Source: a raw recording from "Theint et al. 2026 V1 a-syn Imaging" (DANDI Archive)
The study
Lewy body dementias involve alpha-synuclein aggregates in cortical neurons and impaired visual perception. The authors inject primary visual cortex (V1) of Thy1-jRGECO1a mice with alpha-synuclein pre-formed fibrils, which seed such aggregates, or a control solution, and image the awake mice through a cranial window over the following months.

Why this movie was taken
It is one of many recordings made to measure spontaneous and visually evoked activity. The mouse is awake and head-fixed before a black screen, 2 months after injection; the file does not say whether fibrils or control were injected. Two-photon imaging of upper-layer V1; the red calcium indicator jRGECO1a brightens in neurons and their processes when they fire. Aggregates are not reported. Left: fluorescence, fixed contrast. Right: same field, dF/F against each pixel's 30th percentile in this clip, smoothed, black 0% to white +60%; faint flickering grain is photon noise. Pixels 1.1 µm. The clip is 600 of 3000 raw frames (10 Hz), 4 averaged per frame: 150 frames, 0.4 s apart, 0 to 59.6 s. Frames are rigidly aligned; motion in depth and bleaching are not corrected. The picture may be rotated or mirrored.

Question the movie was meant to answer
Which neurons and processes, if any, are active without visual stimulation, when and how strongly, and is activity isolated or shared across the field?

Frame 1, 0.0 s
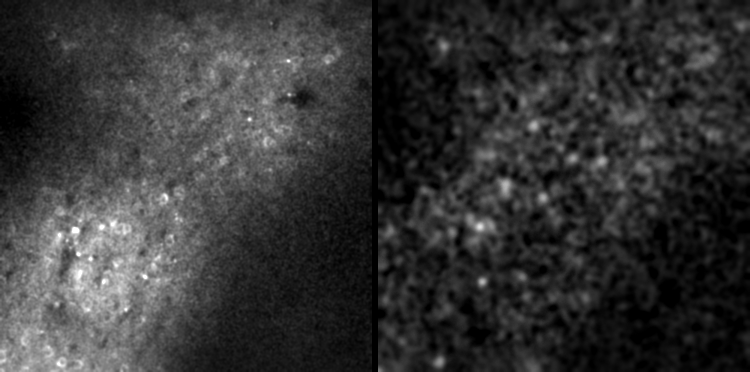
Excitatory cortical neurons in upper-layer V1 of an awake mouse are being watched through their own calcium. When a Thy1-jRGECO1a neuron fires, voltage-gated channels admit calcium and the indicator brightens within tens of milliseconds. In V1 of such mice it then loses half its signal in about 0.11-0.18 s [PMC6181368], so each 0.4 s frame blurs single spikes, mostly reports bursts, and can show a burst gone by the next frame. In the raw image, several cell bodies appear as small rings because the indicator carries a nuclear export signal. The haze between them is neuropil, the dendrites and axons of many cells. Small, solid bright spots may be processes cut in cross-section, brightly filled cells or indicator accumulated in lysosomes, which these mice are known to show [PMC6181368]; brightness alone does not mean firing. Dark gaps are probably vessels, and the dim flanks yield too little signal to judge silence there.

With no stimulus, any firing reflects recurrent drive, thalamic input and arousal, the ongoing activity that seeded alpha-synuclein might alter, though this animal's treatment is unknown.

At this moment a few compact sites, including one with weakly raised neighbours in the bright neuropil region, stand modestly above baseline, and the neuropil is weakly raised across much of the tissue. One frame cannot separate decaying transients from chance fluctuations.

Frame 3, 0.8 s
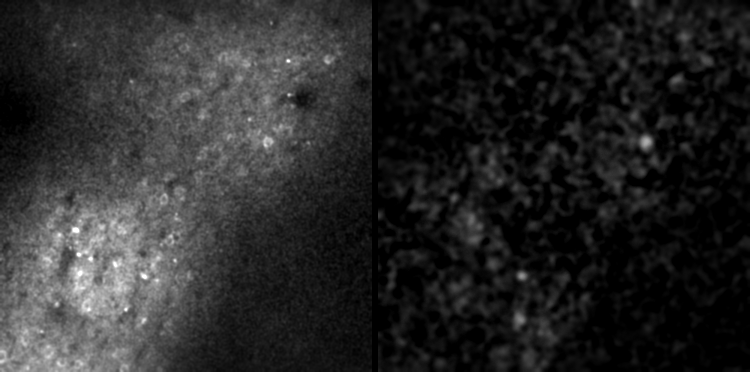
One neuron beside the dark gap, probably a vessel, fired a brief burst on its own. Its ring-shaped soma was near baseline at 0.0 s, passed the +60% ceiling by 0.4 s, and has now fallen to about two thirds of that ceiling. A rise within one frame and a slower fall fit calcium rushing in through voltage-gated channels during a few closely spaced spikes, then being pumped out and released by the indicator. A signal this strong 0.4 s later suggests that some spiking continued after the first rise, since the indicator alone would halve in under 0.2 s. Spike number cannot be read from this.

No other cell body responded comparably, so the burst was not part of a field-wide event. A weak elongated patch nearby rose at 0.4 s and is gone now, too brief to call a partner cell or process. Most of the candidate sites at 0.0 s have faded too, and were either small decaying transients or noise. The neuropil is about 6% dimmer than at 0.0 s while resting rings and bright spots keep most of their contrast, so less shared input in the surrounding axons and dendrites is the more likely reading than a change of depth.

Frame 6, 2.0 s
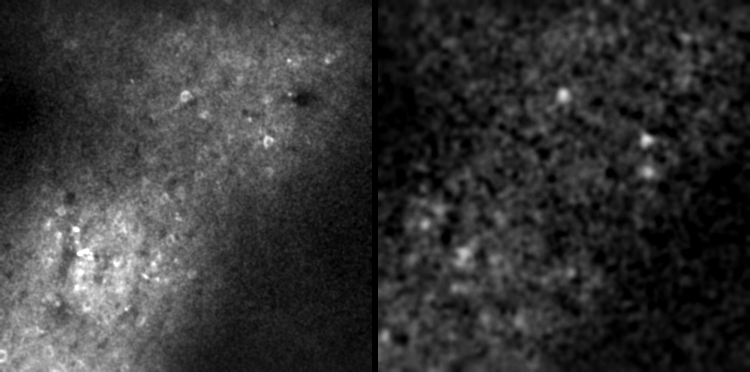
The network moves from isolated firing to a moment of shared activity. The neuron beside the dark gap had nearly recovered by 1.2 s, as expected once calcium is cleared. At 1.6 s one compact site in the bright neuropil region flashed alone and faded within a frame.

By 2.0 s several sites rise together: that first neuron again, a neighbour just below it, a distant ring-shaped soma, and a cluster in the bright region. The distant soma shows a clear resting ring at 1.2 and 1.6 s and brightens in place, which supports calcium entry. A faint thin line leads away from it, possibly its dendrite. The neuropil also brightens across much of the field, about 7% above its usual level, suggesting many axons and dendrites gained calcium at once. Shared recurrent or thalamic input, perhaps with an arousal shift, could do this.

Movement cannot be excluded, but the resting rings and bright spots keep their contrast, which a clear shift in depth would disturb. Neuropil signals that rise and fall together over at least 200 µm, apart from any stimulus, are known in mouse V1 [PMC5519560].

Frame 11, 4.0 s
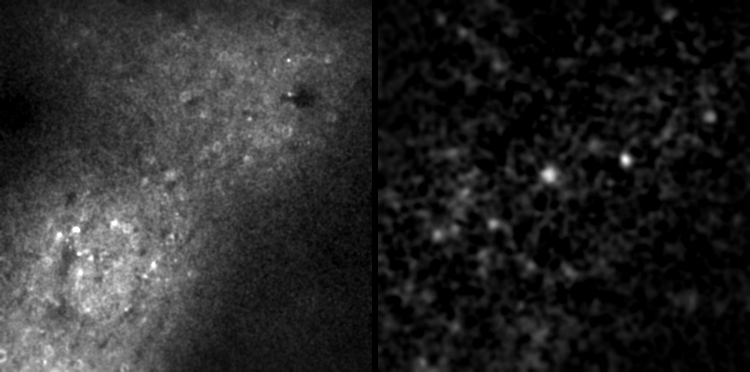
The network fires as a relay of changing cells. Of the sites that rose at 2.0 s, the neuron beside the dark gap stays bright at 2.4 s, supporting real firing, while its neighbour has gone. The distant ring-shaped soma is bright at 2.0-2.4 s, falls toward its resting ring at 2.8 s, and is bright again at 3.2-3.6 s. Its ring never leaves view, so it probably fired two bursts. A site in the bright region passes the +60% ceiling at 2.4 s, partly decays by 2.8 s and is gone by 3.2 s, as expected for a calcium transient after a burst.

New sites then light up at 3.2 s. One bright-region site, rising at 3.2 s, exceeds the ceiling at 3.6 s, with thin lines radiating from it, probably its dendrites filling with calcium as spikes back-propagate. It is faint by 4.0 s, when two other sites flash in the middle of the field.

Neuropil is raised at 2.0-2.4 s, lower at 2.8 s, raised again at 3.6 s and low now. Compact sites are most numerous at 3.2-3.6 s, about ten at once, so pulses of shared input probably rode on this relay.

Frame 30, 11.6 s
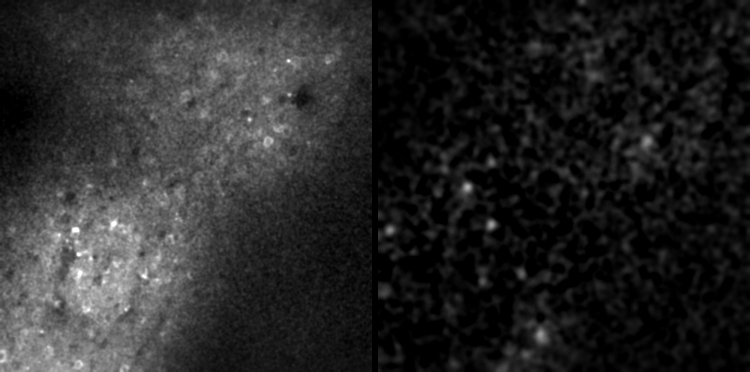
The network keeps firing sparsely, with single cells or small groups active at different times rather than in one shared burst. The two mid-field sites active at 4.0 s have faded by 5.2 s; one of them, lasting from 4.0 to 4.8 s, rises again at 9.6 s. One compact site in the bright region, raised at 4.0-5.6 s, passes the +60% ceiling at 8.0-8.4 s, is back near baseline by 9.2 s and rises weakly again by 11.6 s. The bright spots beside it do not flash with it at 8.0 s, which favours repeated bursting of one cell or process. A second site nearby is raised at 6.4, 8.0 and 9.2 s, more weakly. In the dimmer tissue away from the dark gap, a site bright at 3.2-3.6 s reaches the ceiling again at 10.8 s and is gone a frame later.

By 11.6 s the neuron near the dark gap that fired at 0.4 and 2.0-2.4 s has brightened modestly again. Recurrent input probably recruits changing subsets.

At 5.2 s the neuropil falls about 10% across the field, dim flanks included, yet resting rings and spots keep nearly all their contrast. A simple loss of light would dim both equally, so a shared fall in neuropil calcium is the likelier reading, with scattered light carrying it into the flanks.

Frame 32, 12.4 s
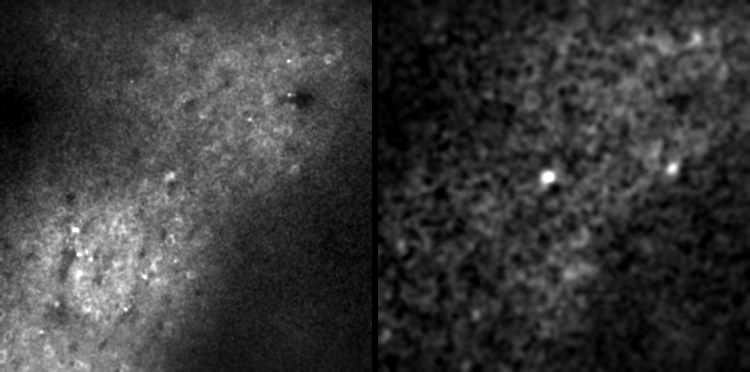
One neuron ends a burst as two other sites begin theirs, during a broad rise in neuropil activity. At 12.0 s the soma near the dark gap, active since 11.6 s, reached about the +60% ceiling. By 12.4 s it is back at its faint resting level, its ring hard to see against the brighter haze. The indicator halves in under 0.2 s, so clearance within one frame is enough to explain this if spiking stopped.

Two compact sites now reach the ceiling. The mid-field one is where a site was active at 4.0-4.8 and 9.6 s and was weakly raised at 12.0 s, so renewed firing of the same cell or process is likely. The other, below and beyond the neuron that just fell silent, is new; it could be a burst or a structure newly in focus.

Neuropil brightens broadly, about 13% above its usual level in the upper field but only about 5% in the bright region. That uneven rise, with most resting rings and spots keeping their contrast, fits many axons and dendrites gaining calcium together, perhaps with arousal. A small depth shift cannot be excluded.

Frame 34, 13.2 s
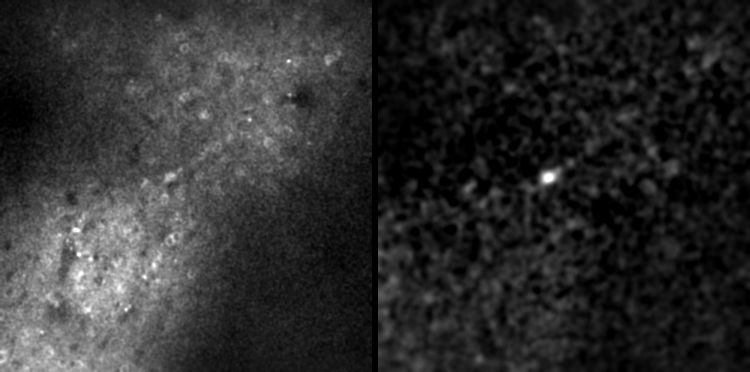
Two neighbouring parts of the network fire on different schedules as the broad activity subsides. The compact site below and beyond the soma near the dark gap stays above the +60% ceiling through 12.8 s, then is gone by 13.2 s. It brightens in one fixed place for two frames and vanishes within 0.4 s, which ordinary calcium clearance with this indicator can produce; it shows no clear resting ring, so a passing change of focus remains possible. The soma near the dark gap stays close to baseline, its ring faintly visible, so its burst is over.

The mid-field site behaves differently: it drops to a weak double spot at 12.8 s, then exceeds the ceiling again at 13.2 s. With its earlier activity, this favours two bursts of one cell, each a fresh calcium entry. A faint line leads from it toward the dark gap in the raw image, possibly a dendrite.

Neuropil falls sharply in the upper field, from about 10% above its usual level to near it, while resting structures keep their contrast. The shared input that probably raised it has weakened.

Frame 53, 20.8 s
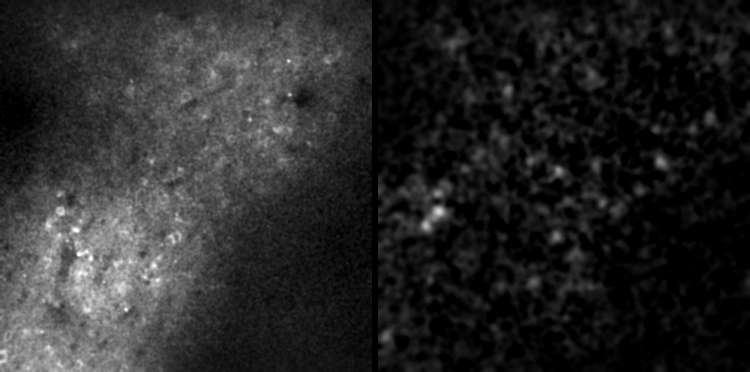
The network keeps firing sparsely, handing activity from one small set of cells or processes to another. The mid-field site stays at the ceiling at 13.6 s, weakens by 14.4 s, is gone by 15.6 s, and fires again at 17.2 s. A ring-shaped soma at the bright region's edge flares alone at 14.0 s while the neuropil is low. The site in the dimmer tissue away from the dark gap fires at 14.4 s and more weakly at 19.6 s. The bright-region site active at 8.0 s bursts again at 15.2 s and from 16.8 to 17.6 s, so it peaks together with the mid-field site at 17.2 s. Another edge soma follows at 17.6 s. By 18.4 s a cell near the dark gap reaches the ceiling, while a lower edge soma rises and decays through 19.6 s. Such staggered rises and decays fit independent bursts within a recurrent network, with occasional overlap.

At 20.8 s three neighbouring sites brighten together at the bright region's edge, matching small rings in the raw image. The strongest already showed a faint ring at 20.4 s and brightens in place, so co-firing of neighbouring somata under local shared input is more likely than their entering focus.

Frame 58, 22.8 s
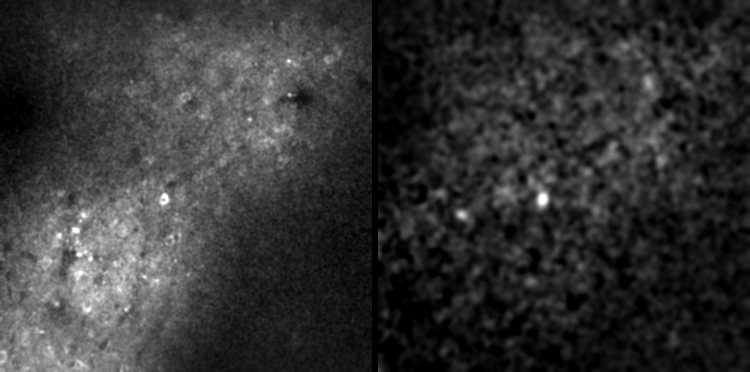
One neuron at the edge of the bright region, toward mid-field, fires what is probably its strongest burst so far, after an earlier one at 17.6 s. Its ring-shaped soma brightens modestly at 21.6 s, falls near baseline by 22.0 s, then passes the +60% ceiling at 22.8 s. The ring stays visible through the dip, so renewed calcium entry explains the jump.

Other sites flash separately: one beside the dim flank at 21.2 s, and another at the far upper edge at 21.6 s, each gone within a frame. The three-site group from 20.8 s fades by 21.6 s; the ring of its most prominent soma is still bright at 21.2 s, dim at 21.6 s and barely visible at 22.0 s, a decay in place that supports co-firing.

At 22.4 s the neuropil drops about 14%, even in the dim flanks, then rebounds broadly, more in the upper field than in the bright region. Resting rings and spots lose only about 5% of their contrast, so a simple loss of light does not explain the drop. A brief lull in shared input followed by its return is probable, though movement could add to it. A smaller bright-region site appearing at 22.8 s remains ambiguous.

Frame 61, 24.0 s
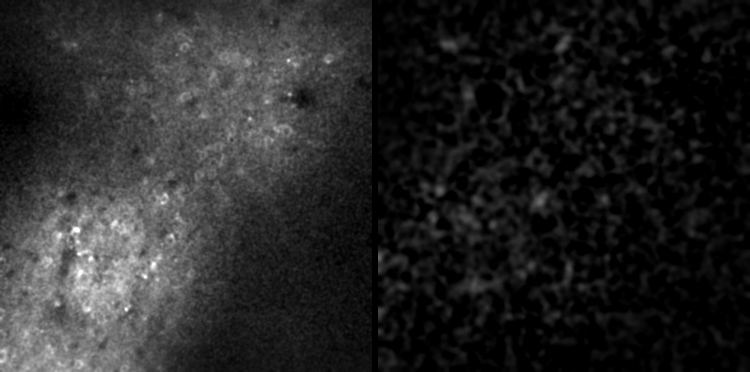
One neuron's strong burst ends while other cells take brief turns. The soma at the bright region's edge falls to about three quarters of the ceiling by 23.2 s and about a fifth of it by 23.6 s, as expected when spiking stops and calcium is cleared. Its soma remains detectable above its surroundings, and by 24.0 s the ring brightens modestly again, probably from a few more spikes, although a small focus change could contribute.

A separate ring-shaped soma in the upper field, the one active at 2.0-3.6 s, brightens at 23.2 s, weakens at 23.6 s and is at baseline now, fitting another brief burst. Near the upper edge, two sites are strongest at 23.6 s and faint by 24.0 s; one was already rising at 23.2 s, so they may not have fired together. The small bright-region site from 22.8 s vanished within a frame, as a brief transient may, but its firing is unproven.

Neuropil peaked at 23.2 s, about 9% above its usual level, and has now returned to about that level while rings remain visible. The shared input that probably raised it has subsided, rather than the network falling silent.

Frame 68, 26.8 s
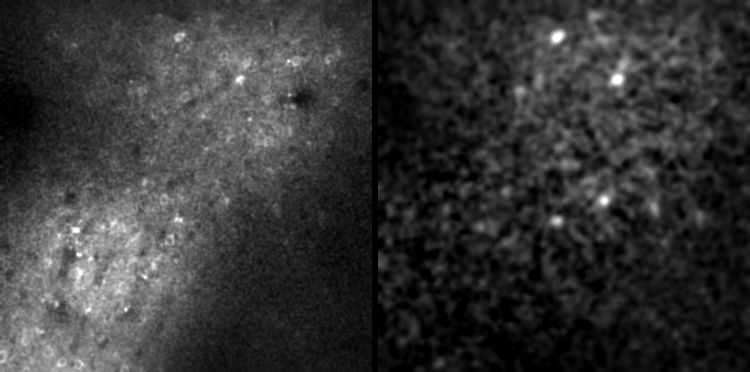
The upper field becomes the more active part of the network, with several neurons firing in a staggered sequence. The soma at the bright region's edge brightens again at 24.8 s with its ring still visible, so its firing had not finished at 24.0 s.

At 26.0 s an upper-field ring-shaped soma flares, then is dimmer at 26.4 s as two sites beside it rise, probably neighbouring cells or dendrites. A ring above the dark gap is raised at both times and fades now while still visible, as calcium clearance predicts.

Two upper-field sites now pass the +60% ceiling. One is a soma whose ring was already faintly visible near baseline at 26.4 s, favouring a real burst; the other lies close to a site rising then. Of two mid-field sites, one was also rising, while the other flashed before at 21.2 s, so repeated firing is plausible.

Neuropil fell about 14% by 25.6 s and rebounds now to about 12% above its usual level in the upper tissue, while the bright region only returns to its usual level. Resting rings and spots lost little contrast at the low point. This regional rebound, alongside the upper-field bursts, supports local shared input, though movement is not excluded.

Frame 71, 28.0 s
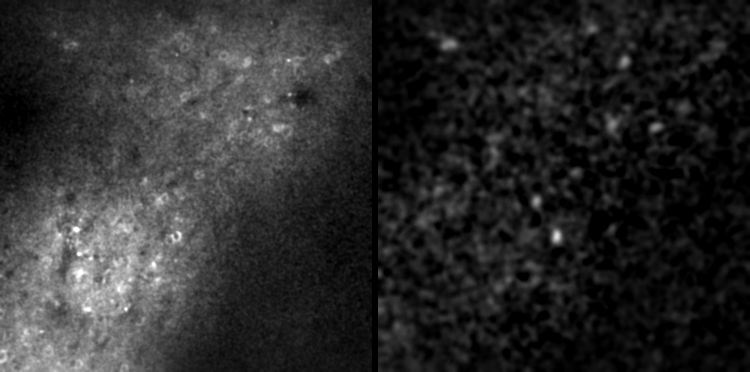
Activity in the upper field passes between two adjacent sites, then dies down. The compact site still strong from 26.8 s stays high at 27.2 s as its neighbour, faintly raised before, brightens. By 27.6 s the neighbour passes the +60% ceiling and the first is faint; by 28.0 s the neighbour is fading too. Both glow together at 27.2 s in fixed places, which suggests two cells or processes bursting in sequence. A 0.4 s lag cannot show that one drove the other.

The upper-field soma and both mid-field sites from 26.8 s drop sharply by 27.2 s with the surrounding neuropil. Loss within one frame is what this indicator's decay allows once firing stops, so their bursts and the shared input behind them probably ended together.

A site near the dim upper flank peaks at 27.6 s and decays. At the bright region's edge, the lower soma, whose ring was already visible at 27.6 s, brightens now, a new burst like its earlier one at 18.4 s. Firing remains sparse and staggered.

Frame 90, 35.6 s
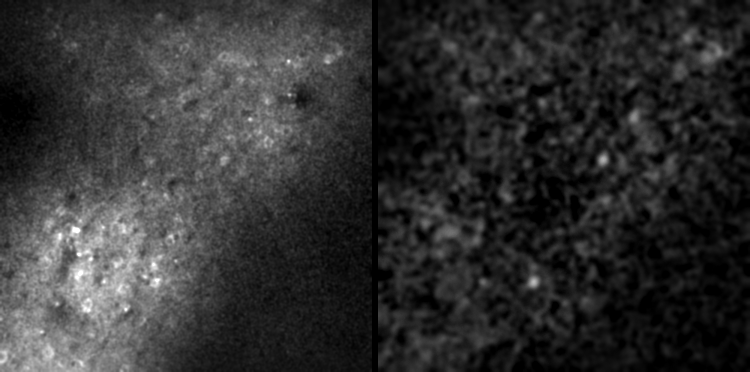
Single cells fire strongly while the rest of the network is mostly quiet. A spot in the upper part of the field reaches the +60% ceiling at 28.4 s with a weaker neighbour and is nearly gone a frame later. The clearest burst is by a cell just below the dark gap: it nears baseline at 29.2 s, reaches the ceiling at 29.6 s, and falls to about 50% at 30.0 s and 38% at 30.4 s in the same place. That fits fast calcium entry, then clearance with some continued spiking. A solid bright structure in the bright region rises from 34.0 s to about 50% at 34.4 s and is low by 34.8 s. It is not a clear ring, so it may be a process or a brightly filled cell, but it brightens against falling neuropil.

The edge soma active at 28.0 s is back at baseline by 29.2 s, as clearance predicts. Neuropil is low at 29.2, 32.0, 33.2 and 34.4 s, by as much as 13%, yet resting rings and spots lose little contrast, so weak shared input is likelier than loss of light.

A mid-field ring-shaped soma is raised at 33.6 s and again from 34.8 s until now, longer than one transient, which suggests sustained firing.

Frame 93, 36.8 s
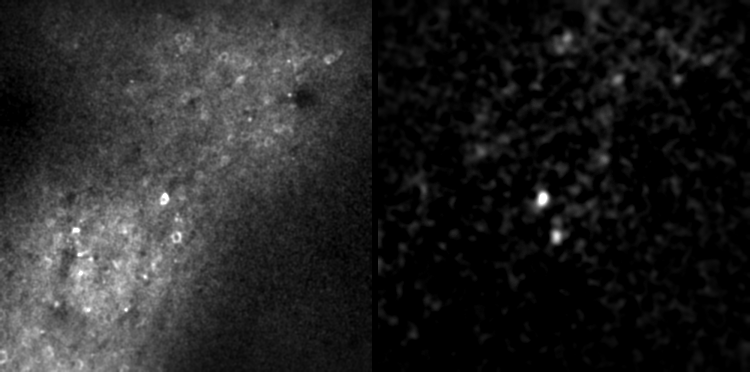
Firing passes from an upper-field neuron to cells at the edge of the bright region nearest mid-field. The upper soma, which also fired at 26.8 s, bursts past the +60% ceiling at 36.0 s and is weak by 36.4 s with its ring still visible, so calcium clearance explains the loss. The two adjacent upper-field sites that fired in sequence at 26.8-28.0 s are active again: the upper one leads at 36.0 s, both are bright at 36.4 s, and only the other remains, faintly. That is the reverse of their earlier order, so neither reliably leads the other.

At the bright region's edge, one soma brightens at 36.4 s, then exceeds the ceiling now at the same place. A ring below it, modestly raised at 36.0 s, brightens again; the site beside it at 36.4 s was a separate spot, now weak. Both somata rise while neuropil falls, so broad optical gain cannot explain them, and local shared input is possible.

The mid-field soma raised at 35.6 s stays moderately raised at 36.4 s and weakens now. The bright-region site's rise did not persist, so its firing remains unproven.

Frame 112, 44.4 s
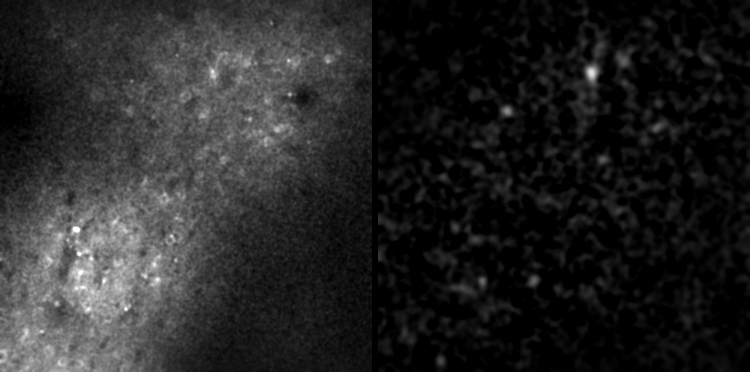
The two neurons at the edge of the bright region finish their bursts, and single cells elsewhere take over. By 38.0 s both somata are near baseline, yet their rings remain visible, so calcium clearance explains the loss and supports real firing at 36.8 s. The upper one took about 1.2 s, longer than the indicator needs, so it probably kept spiking until 37.2 s or later. The lower one rises again at 38.4 s, when the site in the dimmer tissue away from the dark gap also fires.

At 42.4 s the neuron near the dark gap, active at the start and at 12.0 s, bursts past the +60% ceiling together with an upper-field site; by 42.8 s its ring is at about half that and decaying. At 43.2 s the upper edge soma brightens modestly with a ring beside it while most tissue is low, which could be weak co-firing.

Neuropil is lowest at 40.8 s, about 9% down. Resting structures keep nearly all their contrast, so reduced shared input is likelier than an optical loss.

An upper-field site stands out now with a thin extension, probably a soma or dendrite that filled with calcium. No resting ring preceded it, so refocusing remains possible.

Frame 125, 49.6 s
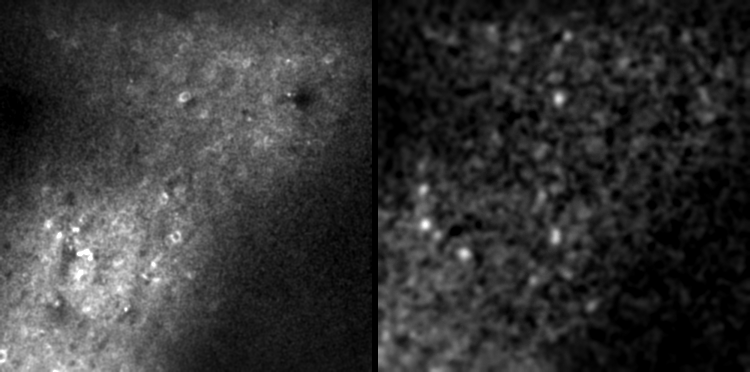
Small groups of neurons now fire together as the neuropil recovers from a lull. An upper-field soma and the lower soma at the bright region's edge burst at 49.6 s. Both rings remain visible near baseline at 48.0 and 48.8 s, then brighten together, so calcium entry explains the change. Bright-region sites, one at the +60% ceiling, rise with them. Shared input could recruit all of these, but a single 0.4 s frame cannot show spike synchrony.

The elongated site from 44.4 s is dimmer at 44.8 s in the same place and gone by 45.2 s, a decay that makes a brief burst more plausible. The soma near the upper edge that fired at 36.0 s, its ring faintly visible at 44.8 s, reaches the ceiling at 45.2-45.6 s. By 46.0 s it is down and one of the two adjacent upper-field sites fires alone. At 47.2 s the three neighbouring sites seen at 20.8 s brighten together again, along with others nearby, which suggests they share input.

Neuropil falls about 9% at 48.0 s and then rises to about 10% above its usual level in the bright region, about 5% in the upper field, and hardly at all in the lower dim flank. So uneven a change favours real input over optical gain.

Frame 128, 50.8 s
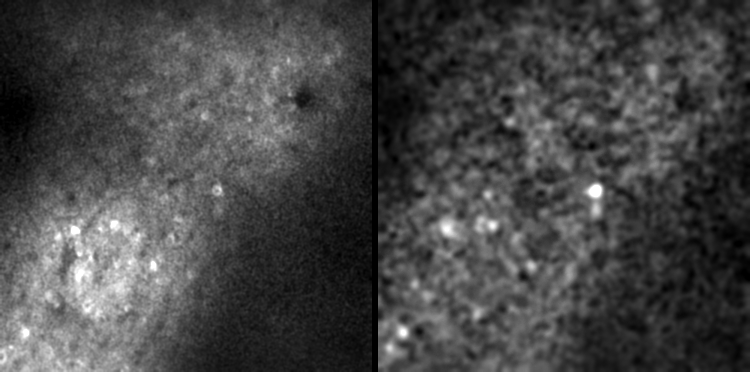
Activity becomes broad just as the plane probably shifts slightly in depth. The upper-field and edge somata active at 49.6 s have fallen by 50.0 s, with the upper one still about half raised. Clearance after brief bursts accounts for this, because the indicator halves in under 0.2 s.

A mid-field ring absent at 50.0 s appears at 50.4 s and exceeds the +60% ceiling now, with a short extension below it, perhaps a proximal dendrite or a neighbouring cell. Its entry without a resting ring may mean refocusing, but firing is equally possible. The bright-region site that burst at 8.0 and 15.2-17.6 s peaks at 50.4 s and is still bright now, and a ring near the lower corner rises.

Neuropil brightens everywhere, now about 15% above its usual level, the broadest rise so far. Unlike earlier swings, this one comes with a loss of fine structure: rings in the upper field fade and spots beside the dark gap weaken. In an awake mouse, movement often accompanies arousal, which raises cortical activity, so shared input and tissue motion probably coincide and cannot be separated here.

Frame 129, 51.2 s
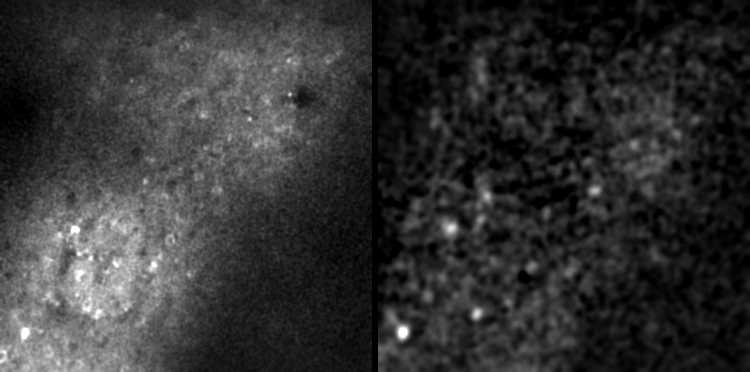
The plane has probably moved back toward its earlier depth, while part of the activity continues. Rings and the small bright spots beside the dark gap regain contrast in the raw image as neuropil falls from about 15% to 5% above its usual level. Motion probably contributed to the apparent changes at 50.8 s, but the neuropil stays raised after fine structure returns, so shared input may have contributed too.

The mid-field soma drops from above the +60% ceiling to a moderate rise, leaving a trace of its ring, and the extension below it vanishes. Calcium clearance within one frame could do this, and so could refocusing. The bright-region site active at 50.4-50.8 s also falls.

Near the lower corner, a cell or process already raised at 50.8 s now passes the ceiling while its surroundings dim. A second lower bright-region site also strengthens. Both rise against falling neuropil, so local calcium entry is the better explanation. Another bright-region site stays raised, so a small group remains active in that part of the tissue.

